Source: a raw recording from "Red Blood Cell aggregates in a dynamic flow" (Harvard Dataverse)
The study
The authors developed automatic detection of red blood cell aggregates in microchannel flow. Human red cells in their own plasma are entrained and sheared by a second fluid stream. The collection covers two samples (#6 at 23 °C, #11 at 37 °C; sample and temperature are confounded), three hematocrits and five flow rates, one recording each.

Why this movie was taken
It is the sample #6, 5% hematocrit, 5 µL/hr, 23 °C condition (listed shear rate 2.3/s). Transmitted light, 20X, about 0.46 µm/pixel (inferred). 60 frames, 0.125 s apart, 0 to 7.4 s; acquired at 160 frames/s and subsampled to 8/s, so faster events are missed. Cropped to the blood layer, with entraining fluid above and wall below (inferred); flow is right to left (inferred). Only the processed video exists. The tint is no stain or identity: it codes detected size in each frame, blue small, green medium, red large (order inferred, limits unknown). Black circles appear to mark centroids. Touching or overlapping cells may be tinted as one object, so a colour change need not mean binding or break-up. Motionless specks are probably dirt. Time since flow onset is unknown; no stimulus is recorded.

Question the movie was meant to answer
What sizes of red cell aggregates are detected under this flow condition, and how are they arranged and carried along?

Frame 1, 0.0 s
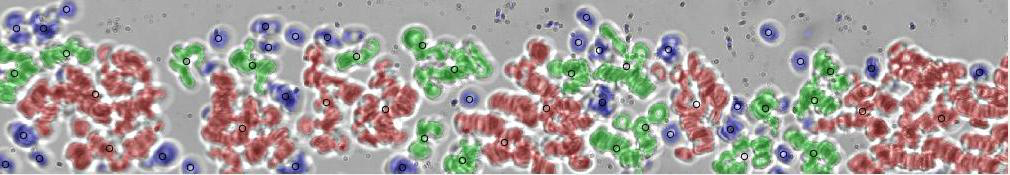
Human red cells in their own plasma are clumping here while a neighbouring stream drags the blood layer along the wall. Red cells are flexible biconcave discs without nuclei. From other work, plasma proteins, chiefly fibrinogen, draw them together face to face into stacks called rouleaux, either by bridging adjacent membranes or by being depleted from the gap between them. The attraction is weak and reversible: slow flow lets cells meet and stay attached, while stronger shear peels stacks apart. This recording probes that balance at a low listed shear rate, 2.3/s, asking which aggregate sizes persist and how they travel.

The blood is already heavily aggregated. Most cells belong to medium or large clusters, and fine parallel banding within many of them shows discs stacked edge-on. In the close-up, short stacks join at angles into a branched network enclosing pockets of plasma, with an apparently separate small object beside it. Wide plasma gaps separate the clusters, so even at 5% hematocrit the cells are distributed very unevenly. Single cells and small groups lie mostly along the border with the entraining fluid, though some sit near the wall; shear may be stripping that border, or these cells may simply not have joined yet. Some large "aggregates" may be only touching or overlapping stacks.

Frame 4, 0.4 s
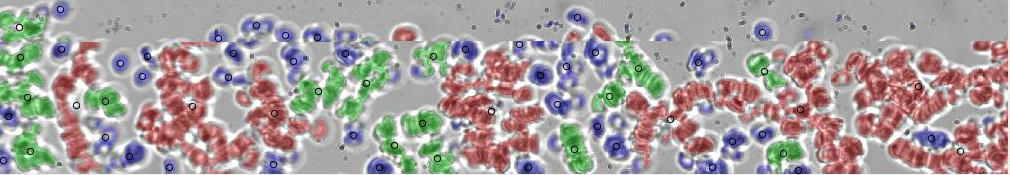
The rouleaux network is carried slowly downstream almost intact, so its bonds appear to hold under this gentle shear. Up to 0.3 s, the clusters, their stacked arms and their plasma pockets keep nearly the same form as they shift together by only a micron or a few; in the close-up, the bent stack and its neighbouring cell travel as a unit. Several cells along the entraining border move at roughly 10 µm/s, against about 5 µm/s near the wall, as expected if the neighbouring stream drags the layer. A few single cells barely move, perhaps because they lie in slower fluid near the channel floor or roof.

Clusters repeatedly change size class without their cells separating, which supports the caution that detected size depends on contact and outlining. At 0.4 s, cells are cut along a horizontal seam: the upper strip continues the drift, but the layer below probably belongs to another moment, so its new arrangement is not evidence of rapid regrouping.

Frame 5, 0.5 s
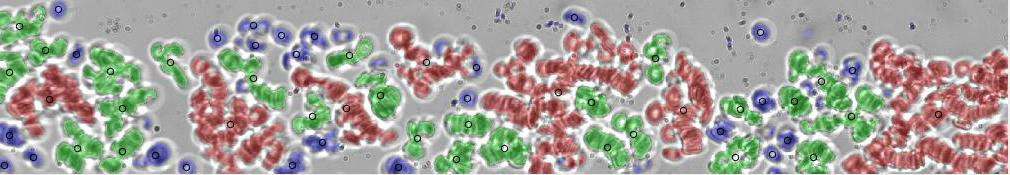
The red cells did not reorganise in this interval. The whole layer again reads as one continuous scene, and the aggregates seen up to 0.3 s are back: over that quarter second the layer as a whole has moved only about 2 µm downstream, or roughly 9 µm/s, in line with the earlier drift. The single cells along the entraining border are also the same loose row. The arch in the close-up is therefore the bent stack of the opening frames, and its replacement of the straight stack at 0.4 s is not breakage and re-bonding. This supports the earlier reading of the seam.

Within the restored layer, the aggregates remain branched. The arch joins short banded stacks at angles around plasma, with medium groups close by but outlined separately. Some of those groups were outlined with their larger neighbours at 0.0 s without having moved away, so detected size is unstable where stacks barely touch. Side-to-side or end contacts between rouleaux probably build such networks, and some may be only overlap. Small objects still line much of the border, but large clusters reach it too, so shear there has not cleared all aggregates.

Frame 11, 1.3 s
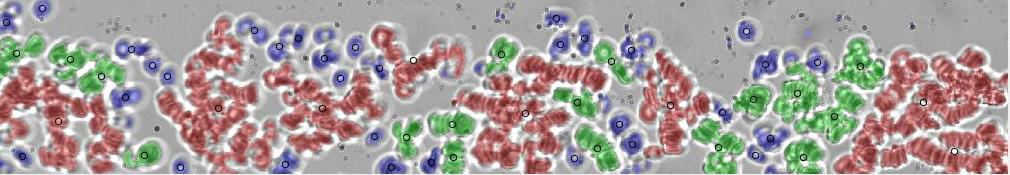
Shear is now deforming aggregates as well as carrying them, and it takes a small one apart. Next to the border, just upstream of the close-up, a Y-shaped medium group unfolds into a string from 0.8 s; by 1.3 s its trailing members are separate single cells with plasma between them. These cells had been joined at edges or tips rather than in a long stack, so weak contacts probably yielded.

In the arched aggregate at the downstream end, the cap advances about 11 µm (roughly 15 µm/s), while the foot of its leading leg, nearer the wall, moves only 7–8 µm. The arch skews, and a notch opens between its cap and trailing leg from about 1.0 s. That leg closes on a slower group nearer the wall, and by 1.1–1.3 s the two touch or overlap. Differential flow can therefore strain one junction while creating another contact, though contact alone does not prove adhesion.

The long straight rouleau in mid-layer keeps its banding while sliding past slower cells beneath it, so the stack itself appears to resist this shear. Elsewhere, aggregates switch size class back and forth without matching cell movements, and I see no net growth.

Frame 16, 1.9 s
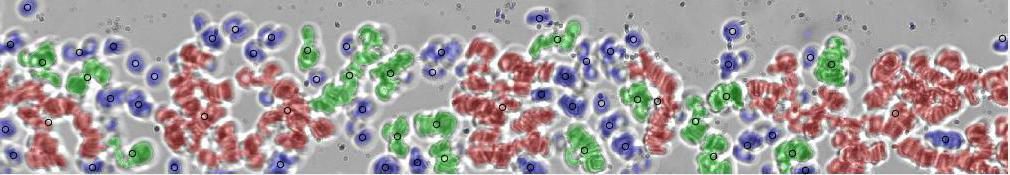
Shear keeps tilting the aggregates, and their joints give way more readily than their stacks. The clearest case is in the network just upstream of the close-up: a short banded stack juts from its downstream face, linked at 1.8 s only by a narrow neck, and by 1.9 s it is separate, with about 2 µm of plasma between it and the network. Its discs travel on together toward a small group ahead.

In the downstream close-up, a stack hanging below a bridge of cells leans downstream: its border-side end advances about 12 µm, its wall-side end about 8 µm. A plasma slit opens beside its upper joint, yet the stack remains in contact, so it is probably pivoting.

Upstream, cells near the border move at 20–27 µm/s, against about 8 µm/s near the wall. A small group there passes beneath a slower lone cell, supporting the idea that the lone cell lies at another depth. Medium groups behind it come to be outlined as one large aggregate, possibly only by contact.

The mid-layer rouleau's upstream end is outlined separately from 1.6 s, but the spacing does not widen; detachment there is unproven.

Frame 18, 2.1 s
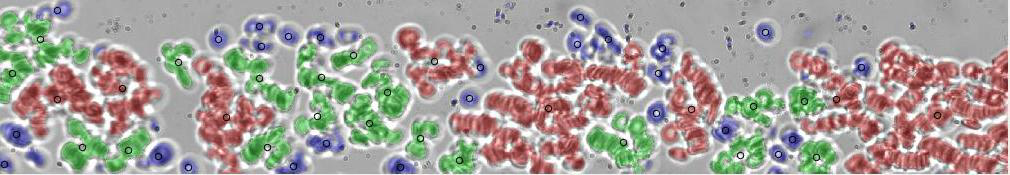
The red cell layer drifts gently until 2.0 s, then a repeated view interrupts it. Up to then, border cells advance about 1–2 µm and cells near the wall 1 µm or less, while the aggregates largely keep their form. The short stack that had just left its network stays clear of it and is now outlined with the small group ahead. That is a change of neighbour, though adhesion is unproven. In the close-up, the stack hanging below the bridge becomes outlined separately, but its spacing barely changes, so detachment remains unproven.

The 2.1 s view is the 0.3 s view again, cell for cell and outline for outline. It is therefore a frame out of place: there was no flow surge, no second set of cells, and no rapid re-bonding behind the arch in the close-up. It does offer a direct comparison over 1.7 s. Between 0.3 and 2.0 s the same layer was carried downstream by roughly 20 µm on average, faster near the border, and its aggregates became skewed while remaining mostly large and branched.

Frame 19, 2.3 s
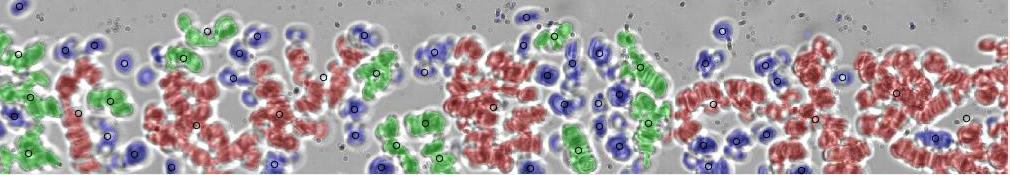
The red cells continue from where they were at 2.0 s; the intervening view was out of place and showed no aggregation or break-up. Over that quarter second, border cells advance about 4 µm (roughly 16 µm/s) and cells beside the wall about 1 µm, so the smooth shear persists and no surge is needed. The short stack that left its network by 1.9 s remains free, and the plasma between them has widened to about 5 µm, which makes a real separation likely.

This view also shows local variety. Large branched clusters still enclose plasma, yet midway along the layer single cells and small groups fill a zone reaching from the border to near the wall. Border shear alone therefore does not explain where unclustered cells lie; uneven contact and incomplete joining probably contribute. In the close-up, a banded stack stands steeply across the flow, so faster plasma at its border end should tilt it. A medium group nearly touches it but remains outlined separately, leaving their attachment unresolved.

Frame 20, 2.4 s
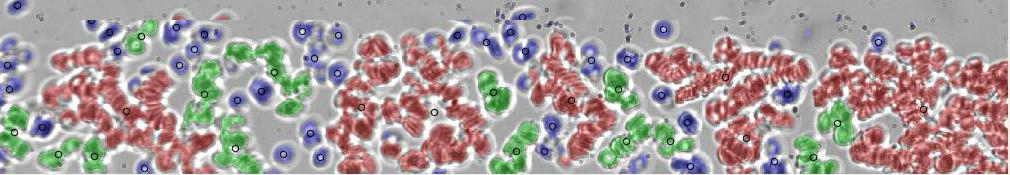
The red cells show no interpretable regrouping in this step, because the frame again joins two moments along a horizontal seam, as at 0.4 s. In the outermost strip, a lone cell and a small group continue downstream by only about 1–1.5 µm (roughly 8–12 µm/s), while clusters just beneath are entirely different. A flow surge would not spare one strip so sharply, so the lower layer must belong to another moment. The steep stack in the close-up is therefore lost from view rather than broken up, and its expected tilting stays untested.

The layer shown below the seam is also heavily aggregated: one branched cluster rings a plasma pocket, and an upstream cluster spans most of the layer. Between them, a long banded rouleau lies nearly along the flow near the border. Shear may have turned it that way, but its history is unseen. Single cells and medium groups occupy the intervening plasma.

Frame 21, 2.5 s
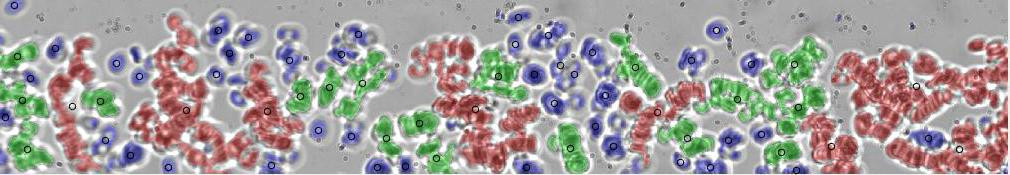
The red cells did not regroup here; the layer again reads as one continuous moment and follows on from 2.3 s. Over that quarter second the clusters, the single-cell zone and the border cells are the same ones, carried about 3–4 µm downstream in most of the layer (roughly 11–15 µm/s) and 1–2 µm beside the wall. The interposed view at 2.4 s therefore records no bond breakage.

The steep banded chain near the downstream end is also back. Its border-side part and its foot have moved nearly the same distance, about 3–4 µm, so it has hardly tilted yet and its face-to-face stacking is intact. In mid-layer, a medium group beside a large cluster is now outlined apart from it with little plasma between, so detachment is unproven.

The mid-layer zone of single cells and small groups still reaches from the border toward the wall. Around it, narrow branched clusters stand across much of the layer, and a large upstream network opens around plasma with a separately outlined small object inside. This weak shear evidently tolerates loose and heavily joined neighbourhoods side by side, probably reflecting uneven earlier contact.

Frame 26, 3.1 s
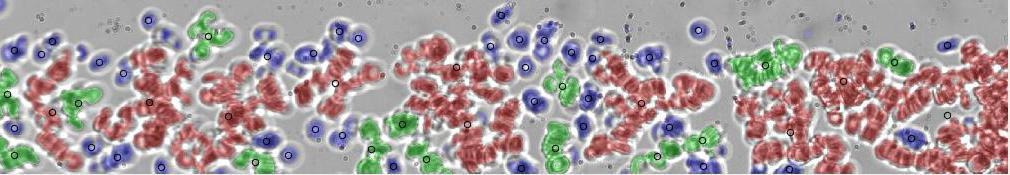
The red cell layer stays continuous through this interval, so real rearrangement can be followed, and shear is again shifting aggregates at their joints. Cells and stack tips along the border advance about 8–13 µm (roughly 13–20 µm/s), single cells near the wall only 2–3 µm (4–5 µm/s). That gradient is only about 0.2–0.3/s, well below the listed 2.3/s if the scale is right, which may help explain why so many stacks survive. It is nevertheless steeper than the roughly 0.17/s of the first two seconds, because the border side has sped up more than the wall side.

In the close-up, a curved chain travels downstream largely intact, but a pale gap opens by 3.0 s at the joint between its cap and border-side arm, while the banded stack below holds. The compact group behind it spreads into a branched form, probably by cells rotating.

Just upstream, a cluster's border tip is outlined separately from 2.9 s, possibly peeling. Behind it, a short stack closes on slower cells and is outlined with their cluster from 3.0 s. Contacts thus form while others loosen; neither lasting adhesion nor net growth is established.

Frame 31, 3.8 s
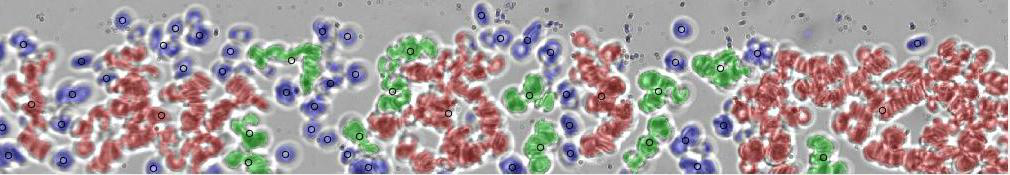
Shear now seems to pull weakly joined cells out of aggregates, as it did with the short stack at 1.9 s. In the branched cluster about a third of the way up from the downstream end, the border-side body moves ahead of a round cell at its trailing tip. From 3.4 s that cell is outlined separately, and plasma between them widens by several microns. Cells at the lower leg also fall away, leaving a medium group with small companions. A bond probably yielded, though overlap at different depths remains possible.

In the downstream close-up, a medium group touches the cluster ahead by 3.3 s. Its inner cells apparently stay with that cluster, while its elongated pair lags (roughly 10 against 15 µm/s) and is clear of it by 3.6 s. This looks like partner exchange, but lasting attachment is unproven. The pair's later change of class reflects outlining.

Upstream, large networks mostly hold; the border stack briefly outlined with them at 3.5 s shows no lasting merger.

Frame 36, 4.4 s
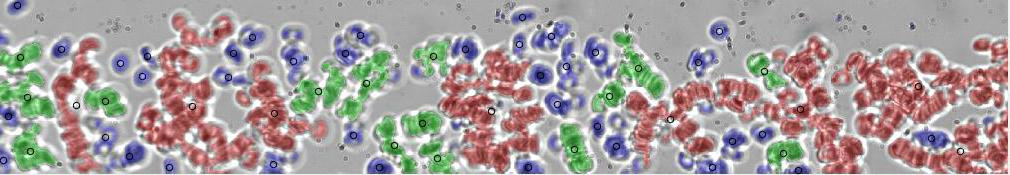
Shear is stretching large red cell networks until some joints part, while face-to-face stacks hold. In the close-up, the curved rouleau is carried downstream, its border-side arm by 7–9 µm and its wall-side foot by about 6 µm. The foot's fine banding persists, but the arm is outlined apart from it from 4.1 s and only a narrow contact or gap is left at 4.3 s, so the bend may have parted.

Behind it, a short chain at the trailing side of the same network leans downstream, and by 4.3 s plasma separates it from the network as a medium group. Farther upstream, the border-side stacks of another network advance about 13 µm while its lower legs move about 7 µm, and the lower group is outlined apart at 4.3 s. That network's link to its larger neighbour also loosens as the leading part runs ahead, though close contact makes full separation uncertain. Meanwhile a compact border group comes to be outlined with the leading part at 4.3 s, perhaps only by contact.

The 4.4 s view returns to the stretch seen between 2.3 and 2.5 s, with the same chain and single-cell zone. It is out of place, so it shows no fate for the stacks just followed.

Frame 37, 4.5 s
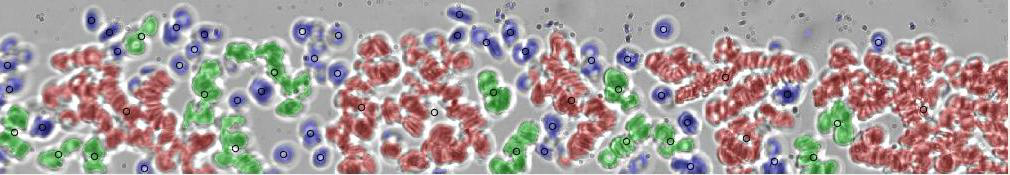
The red cells continue from where they were at 4.3 s, and the joints that had opened stay open. Over that quarter second, stacks along the upstream border advance about 6 µm (roughly 25 µm/s), the border side of the downstream network about 5 µm, and cells beside the wall only 1–2 µm. The different layout at 4.4 s was an earlier moment out of place, so the change between those two views means neither break-up nor joining.

Behind the downstream network, the medium chain that had separated by 4.3 s remains clear of it across a plasma gap, which makes a lasting separation likely. Upstream, the lower group is still outlined apart from the border-side stacks. The compact border group still touches the long banded rouleau there, which lies nearly along the flow with its banding intact, although whether they adhere is unknown.

This stretch is strongly aggregated. Mid-layer, joined stacks ring a plasma pocket, and upstream a very large cluster spans most of the layer. Just downstream of the ring, single cells line a plasma gap from border to wall, again showing uneven clustering.

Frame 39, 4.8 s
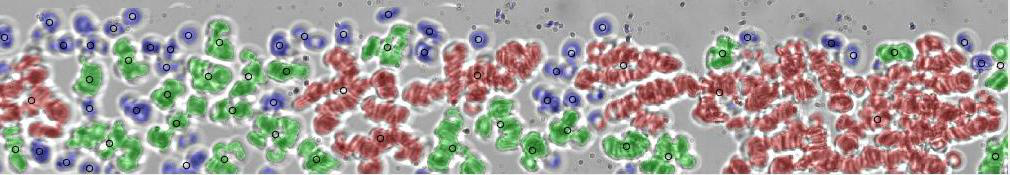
The red cell aggregates mostly ride the flow intact to 4.6 s. During that step, border cells advance about 1–3 µm and most cells near the wall 1 µm or less, and the long rouleau by the border keeps its banding. The ring in the close-up barely changes; one cell inside it is merely outlined separately. The clearest change is behind the downstream network, where the wallward end of the medium chain that separated by 4.3 s now resolves into single cells. That piece is shedding its end cells, although part of the change may be outlining. The steep cluster upstream of the ring is redrawn as a large border-side part and a medium wallward part, but little plasma opens between them, so I read this as an ambiguous joint rather than a break.

At 4.8 s neighbours differ almost throughout while the specks stay put. A match would need jumps of roughly 25 µm against the 1–3 µm expected, so this view probably belongs to another moment and shows nothing about these aggregates' fate. It too sets single cells and medium groups downstream against a very large network upstream.

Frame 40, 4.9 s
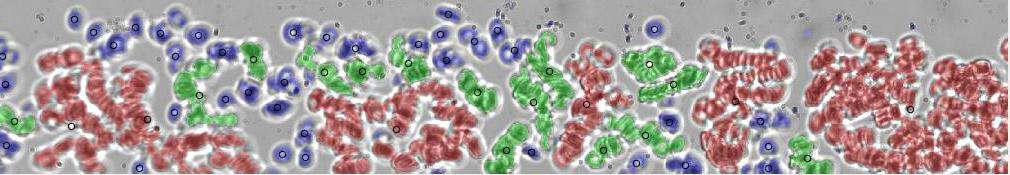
The red cells continue from 4.6 s, so the network in the close-up did not assemble from the small groups seen at 4.8 s, which belonged to another moment. Over that quarter second, upstream border stacks advance about 7–8 µm, the downstream network's border side about 6 µm and cells beside the wall about 1 µm. The compact border group and the slender banded stack beside it, outlined at 4.6 s with the network behind them, are now free of it: they run ahead faster and clear plasma lies between. Contacts made by catching up thus come undone within about half a second, suggesting that they were weak or only overlaps.

In the close-up, a long banded rouleau runs obliquely from near the border toward the wall and meets a second stack in a V, with a plasma cleft on its downstream side. The cluster's centroid lies in plasma between its arms, showing how open these networks are. Its face-to-face stacking looks intact; whether the V joint is bonded or merely overlapping remains unresolved.

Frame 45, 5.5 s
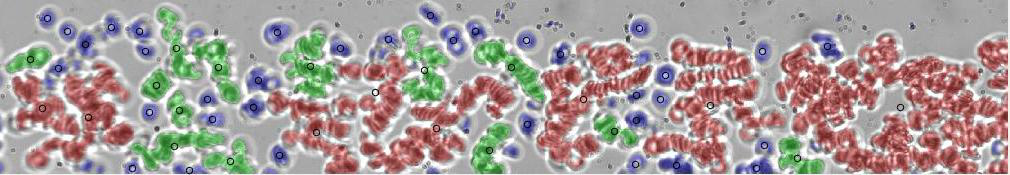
Shear is dismantling the downstream network at its joints, and this time several separations persist. The red cells can be followed throughout: those along the downstream border advance about 12–13 µm (roughly 20 µm/s), those near the wall only 2–4 µm. In the close-up, a two-cell group leaves the border tip by 5.0 s and stays clear, running ahead. From 5.4 s the cells at the oblique rouleau's border end are also outlined apart and pull forward, suggesting peeling from the exposed end. By 5.1 s plasma opens between its wallward end and the slower stack near the wall. The V's two arms still travel together, favouring attachment over chance overlap.

Just upstream, the border side of an arch likewise moves off its lower leg. Farther up, a compact border group and the banded stack beside it catch up with slower cells and are outlined with them from 5.0 s. That is new contact, not proven adhesion.

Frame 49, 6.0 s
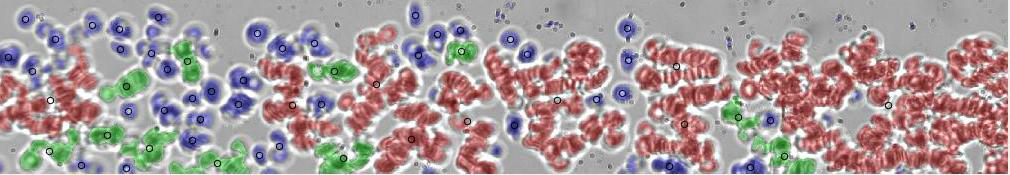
Shear is breaking some contacts and closing others, so aggregate sizes are being reshuffled among neighbours. The red cells can be followed throughout: those along the downstream border advance about 10 µm (roughly 20 µm/s), while cells near the wall move about 3 µm. In the close-up, the trailing stack gains on slower cells closer to the wall; the plasma cleft between them narrows, and the two clusters are outlined as one from 5.6 s onward. On that cluster's wall side, lagging stacks are outlined apart from 5.9 s, probably left behind.

Just upstream, a loose medium chain falls into single cells by 6.0 s, one wallward cell clearly trailing. In mid-layer, a short oblique rouleau parts from its border-end cells from 5.6 s, then meets the arch behind it, resembling the earlier partner exchange.

Farther up, the thick border rouleau slides about 14 µm, past slower stacks, with its banding intact. Its outline alternates between joined and separate, so detachment is unproven, but face-to-face bonds again outlast side contacts.

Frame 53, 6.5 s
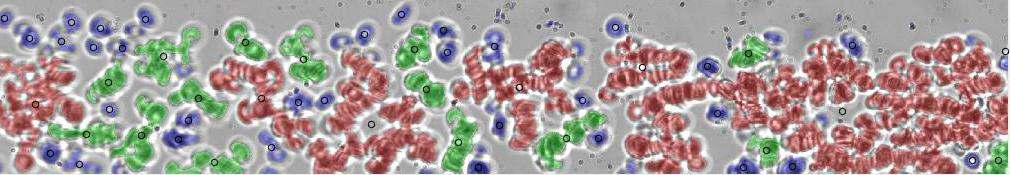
Shear is redistributing cells while stacks hold, and the layer stays trackable: downstream border cells advance about 9–10 µm (roughly 19 µm/s), cells beside the wall only 1–2 µm.

In the close-up, the banded stack's leading end outruns its trailing end (about 28 against 22 µm/s where both can be followed). The chain lengthens, and a pale centre appears at its rear bend from 6.3–6.4 s. The bend is probably unfolding, or a disc there turning face-on, rather than face-to-face bonds stretching, since the banding persists. The border pair catches the slower lone cell; both are briefly outlined with the stack, then apart from 6.4 s, so that merger was only contact. By 6.5 s the stack reaches the small cells ahead.

Mid-layer, a ring-shaped aggregate is opening. Its border part outruns its wallward stack (about 26 against 11 µm/s) and plasma between them widens, but the two still touch and share one outline at 6.5 s. The trailing side of the ring has given way: small cells there are outlined apart at 6.4 s, and the wallward group by 6.5 s. Farther upstream, a network's border tip pulls ahead and is outlined apart from 6.4 s, probably peeling. Below it, an oblique rouleau touches that network by 6.5 s; attachment is unproven.

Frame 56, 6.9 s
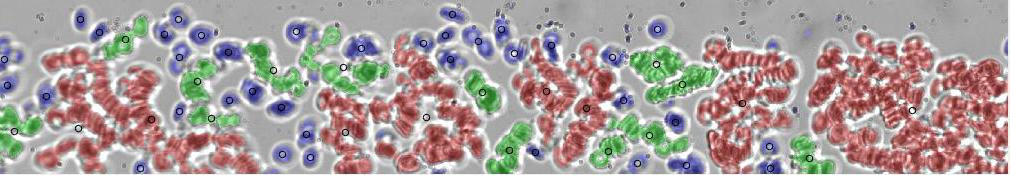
Shear keeps straining side contacts through 6.8 s, the last view that belongs to this sequence. Over that quarter second most border cells advance about 3–4 µm, the fastest near 6 µm, and several near the wall about 2 µm. In mid-layer, a steep banded stack is outlined apart from its border-side cluster from 6.6 s; a narrow plasma gap persists at 6.8 s as the cluster pulls ahead, so this junction probably yielded. In the close-up, pale clefts develop beside the ring-shaped bend, suggesting loosening, but the chain does not clearly part. The small group just upstream passes through all three size classes as stationary specks and neighbouring cells touch its outline, so this is not proven growth. The oblique rouleau further upstream still touches the network behind it; attachment remains unproven.

The 6.9 s view is an earlier moment out of place: its V-shaped network, single cells and slender banded stack are those of 4.6–4.9 s, and its lone border cell lies about 20 µm upstream of where it was at 6.8 s. The close-up's curved medium chain and single cells are therefore not fragments of the aggregate just followed.

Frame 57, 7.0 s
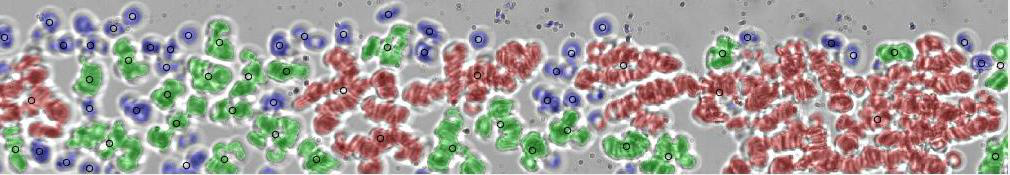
The red cells continue from 6.8 s, and the loosening chain has now come apart. Over that quarter second, border cells advance about 5 µm (roughly 20 µm/s) and cells at the wall less than 1 µm, as before. The chain with the ring-shaped bend, outlined as one large object at 6.8 s, is now several medium pieces and a small one, with pale plasma clefts between the banded stack, the cells of the bend and the group on their wall side. Its rear part no longer bridges to the oblique rouleau behind it. The joints probably yielded while the stack itself held, although tight spacing means some pieces may still touch. The network view at 6.9 s was an earlier moment, so it plays no part in this change.

The layout is also that of the 4.8 s view, cell for cell, which confirms that view was out of place. Single cells and medium groups downstream face a very large, tightly packed network upstream. In the close-up, a short banded rouleau still meets the stack on its wall side through a narrow neck, with plasma on both sides; whether that neck yields is not shown.

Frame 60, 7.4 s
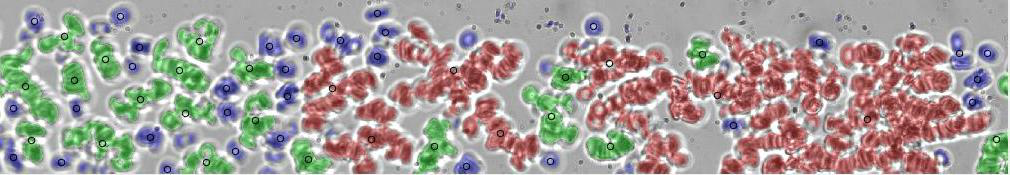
Shear is again loosening side contacts while the stacks hold, and the red cells can be followed to the end of the recording: most border cells advance about 5–10 µm, those near the wall 2–3 µm. Flow is faster than at the start: cells on the border side of the layer now travel at 20–23 µm/s against 12–14 µm/s, and those near the wall at about 7 against 5 µm/s, so aggregates are strained harder.

In the close-up, the oblique chain leans slightly downstream, its border-side part moving 6–7 µm and its foot 4–5 µm, yet it stays connected. Its drop in size class probably reflects outlining and partial exit from view, not break-up. Small cells on its wall side are outlined apart from 7.1 s.

Real loosening seems likelier mid-layer: a medium border group resolves into single cells by 7.1 s and its leading member draws ahead. Downstream of it, a loose chain separates into smaller pieces by 7.3 s, though some are outlined together again.

Faster cells also make contacts. Near the wall, two medium groups are outlined as one large aggregate from 7.1 s, and upstream a border stack overtakes a slower lone cell. Adhesion is unproven. The recording ends with large networks still abundant, some contacts loosening while others form.

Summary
Plasma proteins, probably chiefly fibrinogen, draw red cells weakly face to face into rouleaux, while the neighbouring stream drags the border side faster than the wall side. The layer was already heavily aggregated at 0.0 s and stayed so to 7.4 s. Flow sped up gradually: cells on the border side rose from about 12–14 to 20–23 µm/s and those near the wall from about 5 to 7 µm/s, so the velocity gradient across the cells rose from roughly 0.17 to 0.30/s. The cause is unknown; at the same nominal flow rate, the 10% hematocrit recording slows instead. Aggregates skewed (0.5–1.3 s), leaned, and opened at joints: a Y-shaped group fell into single cells (0.8–1.3 s), a short stack left its network (1.9 s), a trailing chain separated (4.3 s), and a long chain divided (6.8–7.0 s). Banded stacks mostly held, and faster groups met slower ones.

The views at 0.4 s (below its top strip), 2.1, 2.4 (likewise), 4.4, 4.8 and 6.9 s are out of place or repeated. Without them the same layer can be followed from start to end, with no surge and no second set of cells.

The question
The movie answers partly. All three size classes coexist throughout. Large branched networks, built of banded stacks around plasma, dominate and can reach from border to wall; medium groups and single cells line much of the border and fill intervening plasma (3.8 s; downstream at 7.4 s). The large class covers about 50–70% of the tinted area throughout, without a lasting trend, so break-up and new contact appear roughly balanced. All are carried downstream, faster at the border, which distorts the larger aggregates. Absolute sizes are unavailable because class limits are unknown and touching cells merge: between 0.0 and 0.3 s, recognisable large clusters become medium pieces after little travel. One recording cannot isolate the effect of flow rate; in a similar two-stream microchannel at 5% hematocrit, aggregate size was not strongly correlated with shear rate (PMC6053157).

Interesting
1. Joints between stacks open while face-to-face contacts hold (1.9, 3.4–4.3, 4.9–5.5, 6.8–7.0 s). Joint type may set network strength. Contact area alone may not: forced separation of doublets in plasma shows adhesive force rising as contact area shrinks (PMC9763627). Moderately sure; overlap could mimic joints. Test by pulling end, side and face contacts with optical tweezers while varying fibrinogen.

2. Differential speed makes contacts as well as loosening them: an elongated pair leaves one cluster (3.3–3.6 s), and a compact border group leaves the network behind it by 4.9 s and meets slower cells ahead at 5.0 s. Gentle shear might reshuffle partners without changing mean aggregate size. Contact is likely, adhesion unproven. Test with full-rate, depth-resolved tracking, comparing plasma with non-aggregating buffer.

3. Dense networks adjoin fields of single cells and medium groups from border to wall (3.8, 7.4 s). This could reflect uneven collision history, entry conditions or cells differing in adhesiveness. The pattern is clear, its cause a guess. Test by dispersing cells at high shear, then imaging re-aggregation repeatedly with labelled young and old cells.

